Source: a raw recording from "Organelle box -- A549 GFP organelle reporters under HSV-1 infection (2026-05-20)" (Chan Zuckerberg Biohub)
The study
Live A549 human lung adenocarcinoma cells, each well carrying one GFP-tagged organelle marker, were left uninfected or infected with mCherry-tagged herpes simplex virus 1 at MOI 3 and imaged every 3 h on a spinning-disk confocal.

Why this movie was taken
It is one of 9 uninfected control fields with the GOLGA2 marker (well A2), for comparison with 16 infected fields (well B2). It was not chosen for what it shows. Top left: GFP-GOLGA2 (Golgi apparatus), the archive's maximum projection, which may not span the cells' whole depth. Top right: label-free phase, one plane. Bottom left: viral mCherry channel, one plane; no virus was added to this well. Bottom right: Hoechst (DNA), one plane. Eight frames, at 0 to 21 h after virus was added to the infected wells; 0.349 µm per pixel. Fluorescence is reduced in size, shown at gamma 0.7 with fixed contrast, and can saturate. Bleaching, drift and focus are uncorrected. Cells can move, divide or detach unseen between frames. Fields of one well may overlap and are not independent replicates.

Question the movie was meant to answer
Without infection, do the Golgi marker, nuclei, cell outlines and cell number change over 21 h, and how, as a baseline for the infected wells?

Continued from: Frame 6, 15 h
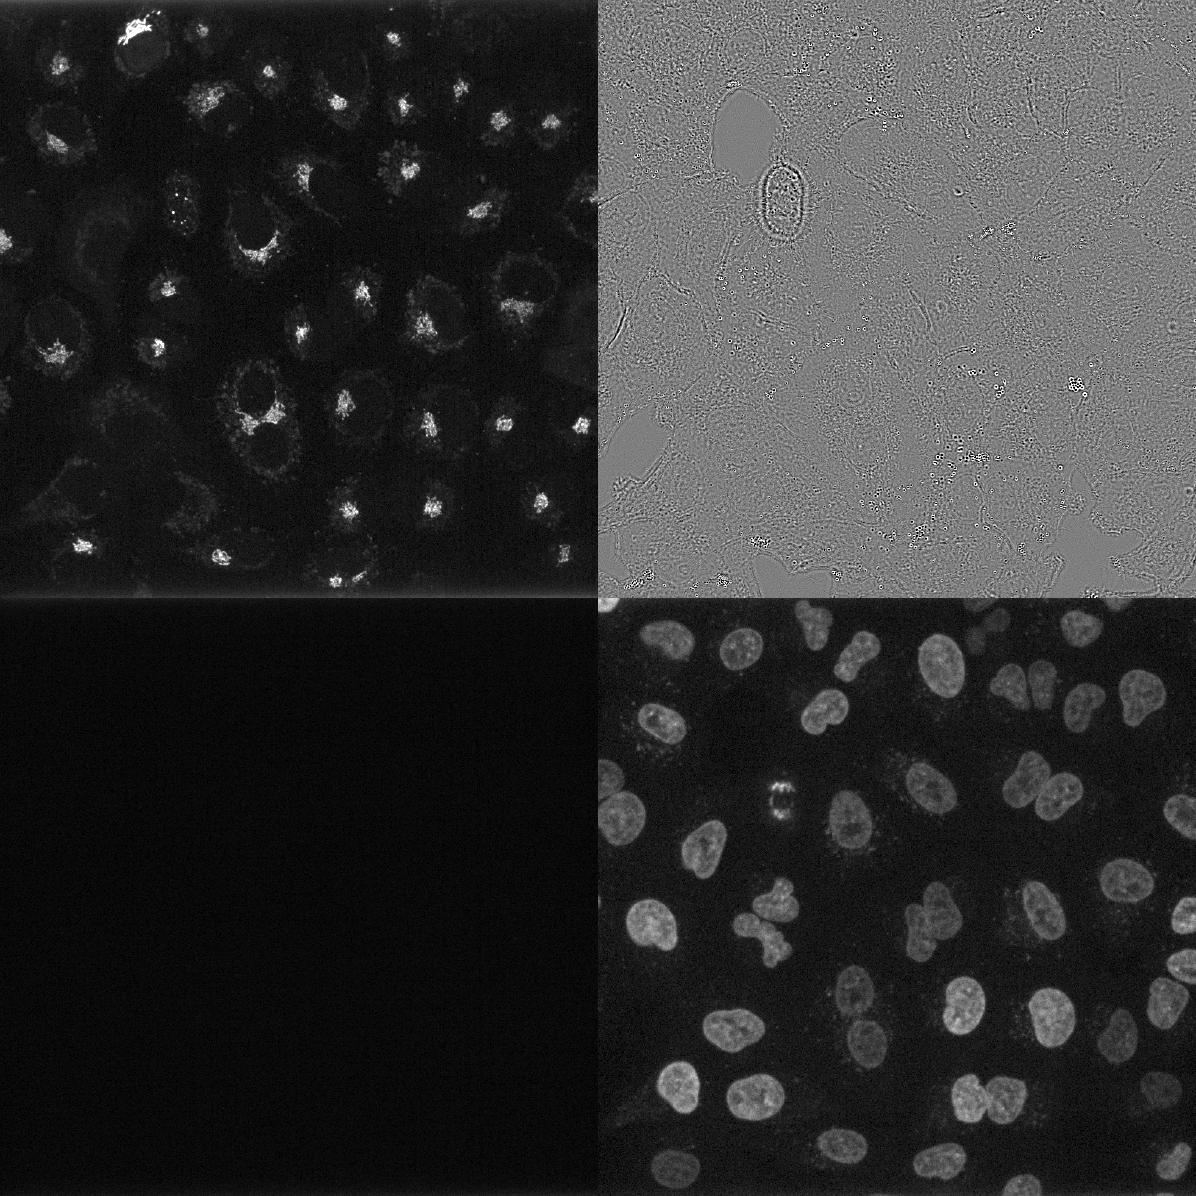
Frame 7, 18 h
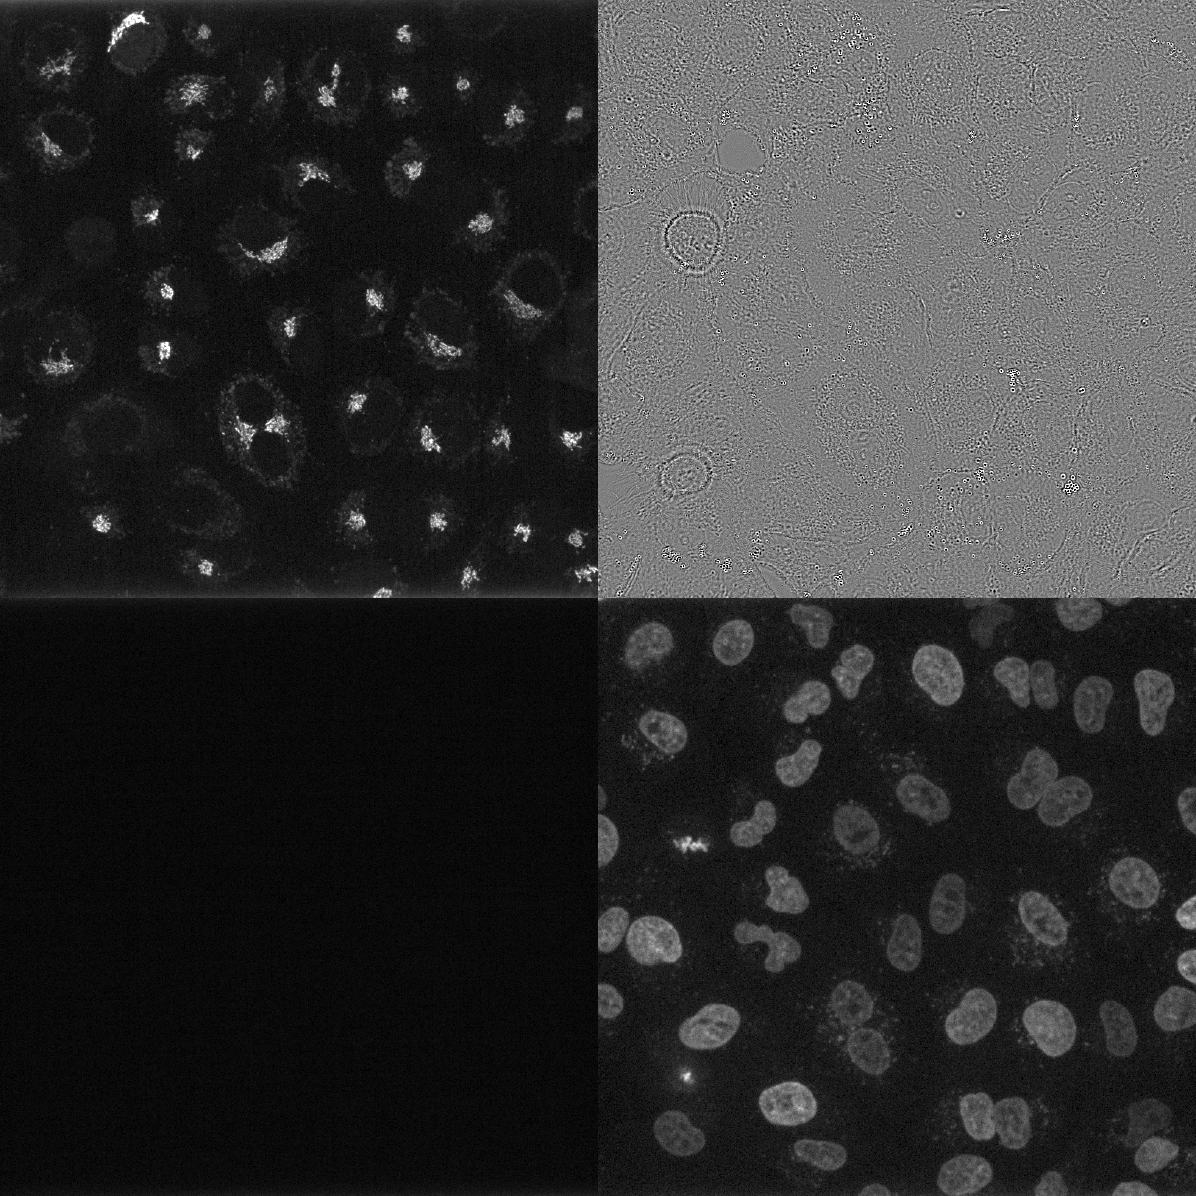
The cells keep cycling, and two weakly marked neighbours on the left have entered mitosis. Both have rounded up on retraction fibres. The upper one's chromosomes form a ragged, edge-on plate, as in late prometaphase or metaphase, and its GOLGA2 is only an even, faint haze. The lower one's DNA is a tiny, intense spot with far less signal than its interphase nucleus had, so most of its chromosomes probably lie above or below this single Hoechst plane. The rounded body on fibres favours mitosis, but its stage cannot be read.

The lower cell was one of the three weakly marked nuclei. It condensed alone while the other two stayed in interphase, each with its own GOLGA2 haze. Nuclei in shared cytoplasm usually enter mitosis together, so this fits three separate cells.

The anaphase cell has finished: two lobed daughters lie in the sheet, each with a compact GOLGA2 cluster, showing again that the Golgi is rebuilt within 3 h. The DNA strand seen between its chromosome sets is no longer visible. The two nuclei left of centre still share GOLGA2, now gathered on both sides of their contact, supporting a binucleate cell. Spreading neighbours have nearly closed the remaining gaps. Viral mCherry is absent.

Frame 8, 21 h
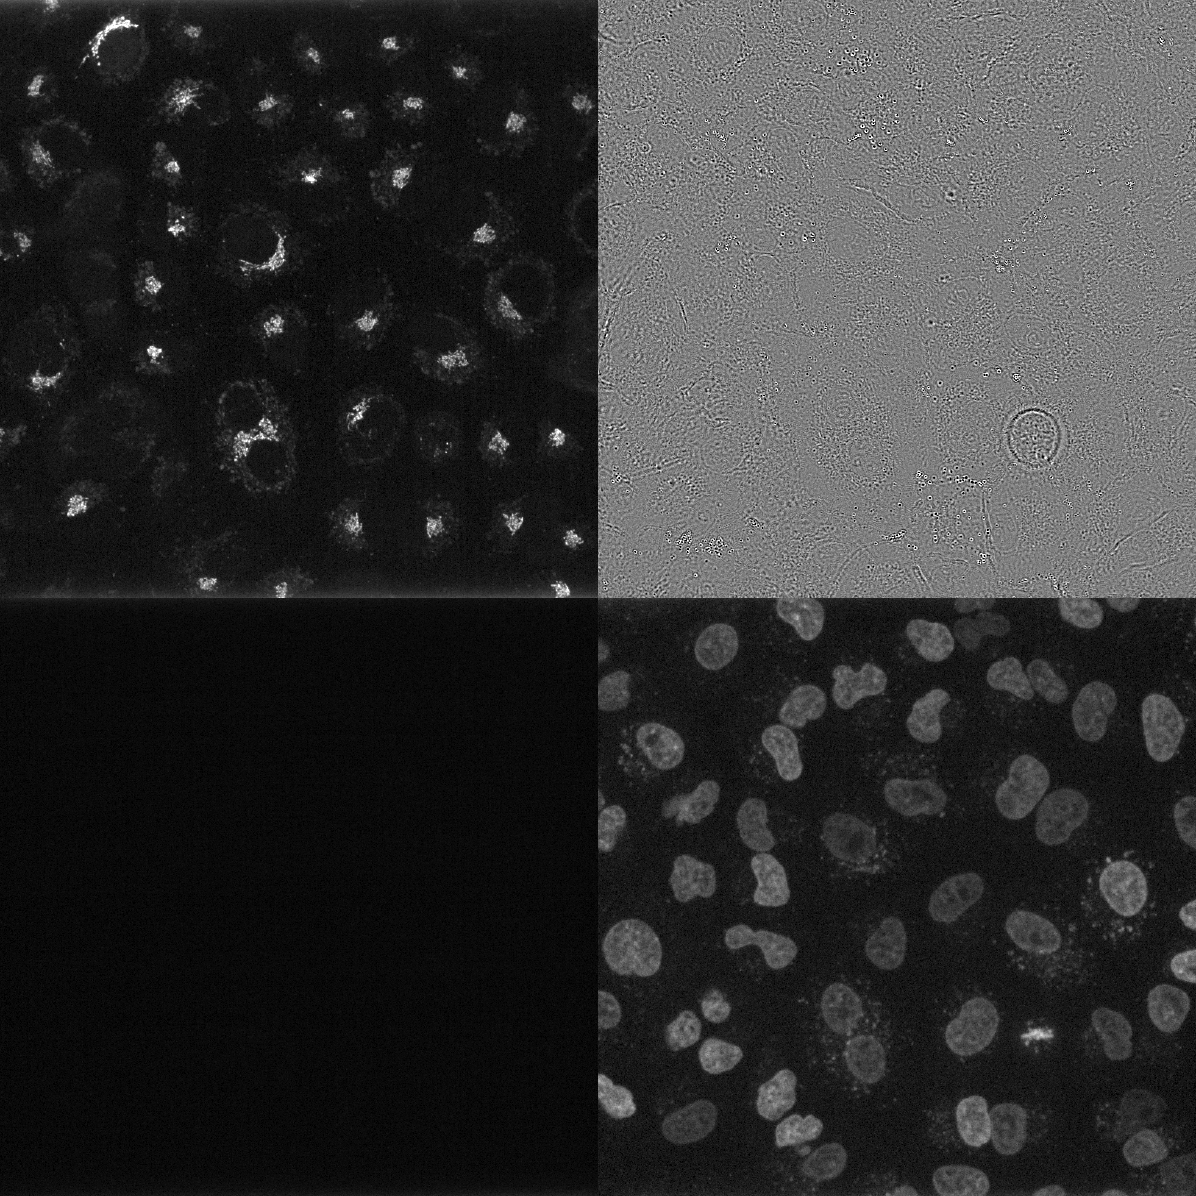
The uninfected cells are still cycling at 21 h. The upper mitotic cell on the left finished dividing: two irregular daughter nuclei lie on either side of its former plate, though their GOLGA2 is too faint to judge reassembly. Near the top, one large nucleus gave way to two smaller ones with compact GOLGA2 clusters. Right of the lower centre, a cell with a compact cluster at 18 h has rounded up in metaphase, its GOLGA2 now haze and small puncta.

The weakly marked cells at lower left divided too. One nucleus of about 280 µm² gave way to two of about 200 and 180 µm². Beside them, three small nuclei replace the oval nucleus and the tiny mitotic spot. Both cells probably divided, because no intact oval nucleus remains and a new, weakly marked nucleus at the nearby field edge could be the fourth daughter. A three-way division with the oval nucleus moving out of view remains possible.

The sheet has closed, and nuclei rose from about 35 to about 60, counting those cut by the edge, through division plus some migration. Hoechst-positive puncta now surround many interphase nuclei. The binucleate cell keeps its shared Golgi, and viral mCherry stays absent. The baseline is therefore a crowding layer with mostly compact Golgi, varied nuclear shapes, and transient dispersal in mitotic cells.

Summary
These A549 cells behaved as a proliferating, spreading epithelium. At 0 h, joined islands with about 35 nuclei bordered bare substrate covering roughly a third of the field. Cells crawled into it, carrying Golgi and nucleus together; bare area fell to about 20% at 6 h, 10% at 12 h and 4% at 15 h, and the sheet was closed by 21 h. Nuclei rose to about 60, through division plus some migration.

In interphase, GOLGA2 marks a Golgi ribbon that in other cells is held near the centrosome by dynein and microtubules. Here it stayed mostly compact, sometimes stretching along the nuclear rim. In mitosis, rounded cells lost that cluster: GOLGA2 became puncta and haze around condensed DNA at 9 h, in anaphase at 15 h and in metaphase at 21 h. The 9 h cell gave two daughters with compact clusters by 12 h, and the 15 h cell did so by 18 h. CDK1-dependent block of vesicle fusion through GM130 [PMC6754406], GRASP phosphorylation [PMC6660245], then dephosphorylation and fusion, probably drives this cycle, letting each daughter inherit Golgi material.

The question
Yes: all four change without virus. Cell number and outlines are answered clearly, by the rising nuclear count and by gaps that close from 0 to 21 h; a second control field closed its gaps at a similar pace. The Golgi and nuclei are answered partly. Dispersed GOLGA2 with condensed DNA is mitotic (9, 15 and 21 h). One interphase cell also showed only haze at 9 h and was compact again at 12 h, either a real transient or blur in that cell. Lobed nuclei occur throughout, some lobes smooth out (6 h), and deep lobes are common in recent daughters at 15 to 18 h. By contrast, in two infected fields of the same experiment most cells had separate GOLGA2 puncta by 12 h, with DNA pushed to the nuclear rim, and gaps that stayed open. Infected cells therefore need DNA state, and persistence over more than one time point, checked before dispersal is blamed on virus. Three-hour sampling misses most of mitosis, weakly marked cells cannot be scored, and nuclear brightness is unreliable: Hoechst fell by over half here, with bleaching and focus uncorrected. Other controls must set the normal range. Viral mCherry stayed absent.

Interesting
1. Two touching nuclei left of centre stayed paired from 0 to 21 h without dividing. Their single GOLGA2 network sat beside the contact until 9 h, then spread between the nuclei from 12 h. This is probably a binucleate cell, perhaps arrested after failed cytokinesis. I am fairly confident of the shared Golgi, much less of arrest. Membrane and centrosome labels, p21 staining and longer tracking would test it.

2. Hoechst-positive puncta surround several interphase nuclei by 12 to 15 h and more by 21 h, and they rise in a second control field too. Dye in lysosomes seems likely; mitochondrial DNA, nuclear damage or mycoplasma are alternatives. The puncta are clear, their identity unknown. LysoTracker, a mitochondrial marker, dye-free controls and a mycoplasma test would separate these. They matter because infected cells could be misread as having cytoplasmic viral DNA, yet two infected fields showed no comparable rise.

3. Some divisions may be imperfect. At 15 h a DNA strand lay between the separating chromosome sets. It could arise from A549 chromosome instability or from the dye and light: the related dye SiR-Hoechst causes anaphase bridges in a light-dependent way [PMC10509460]. Between 18 and 21 h, three small nuclei replaced an oval nucleus and a tiny mitotic spot at lower left; two ordinary divisions with one daughter at the field edge fit best, but a tripolar division is possible. Confidence is moderate for the strand and low for the three nuclei. Imaging tubulin, centrosomes and chromosomes every few minutes, with and without dye, would decide.

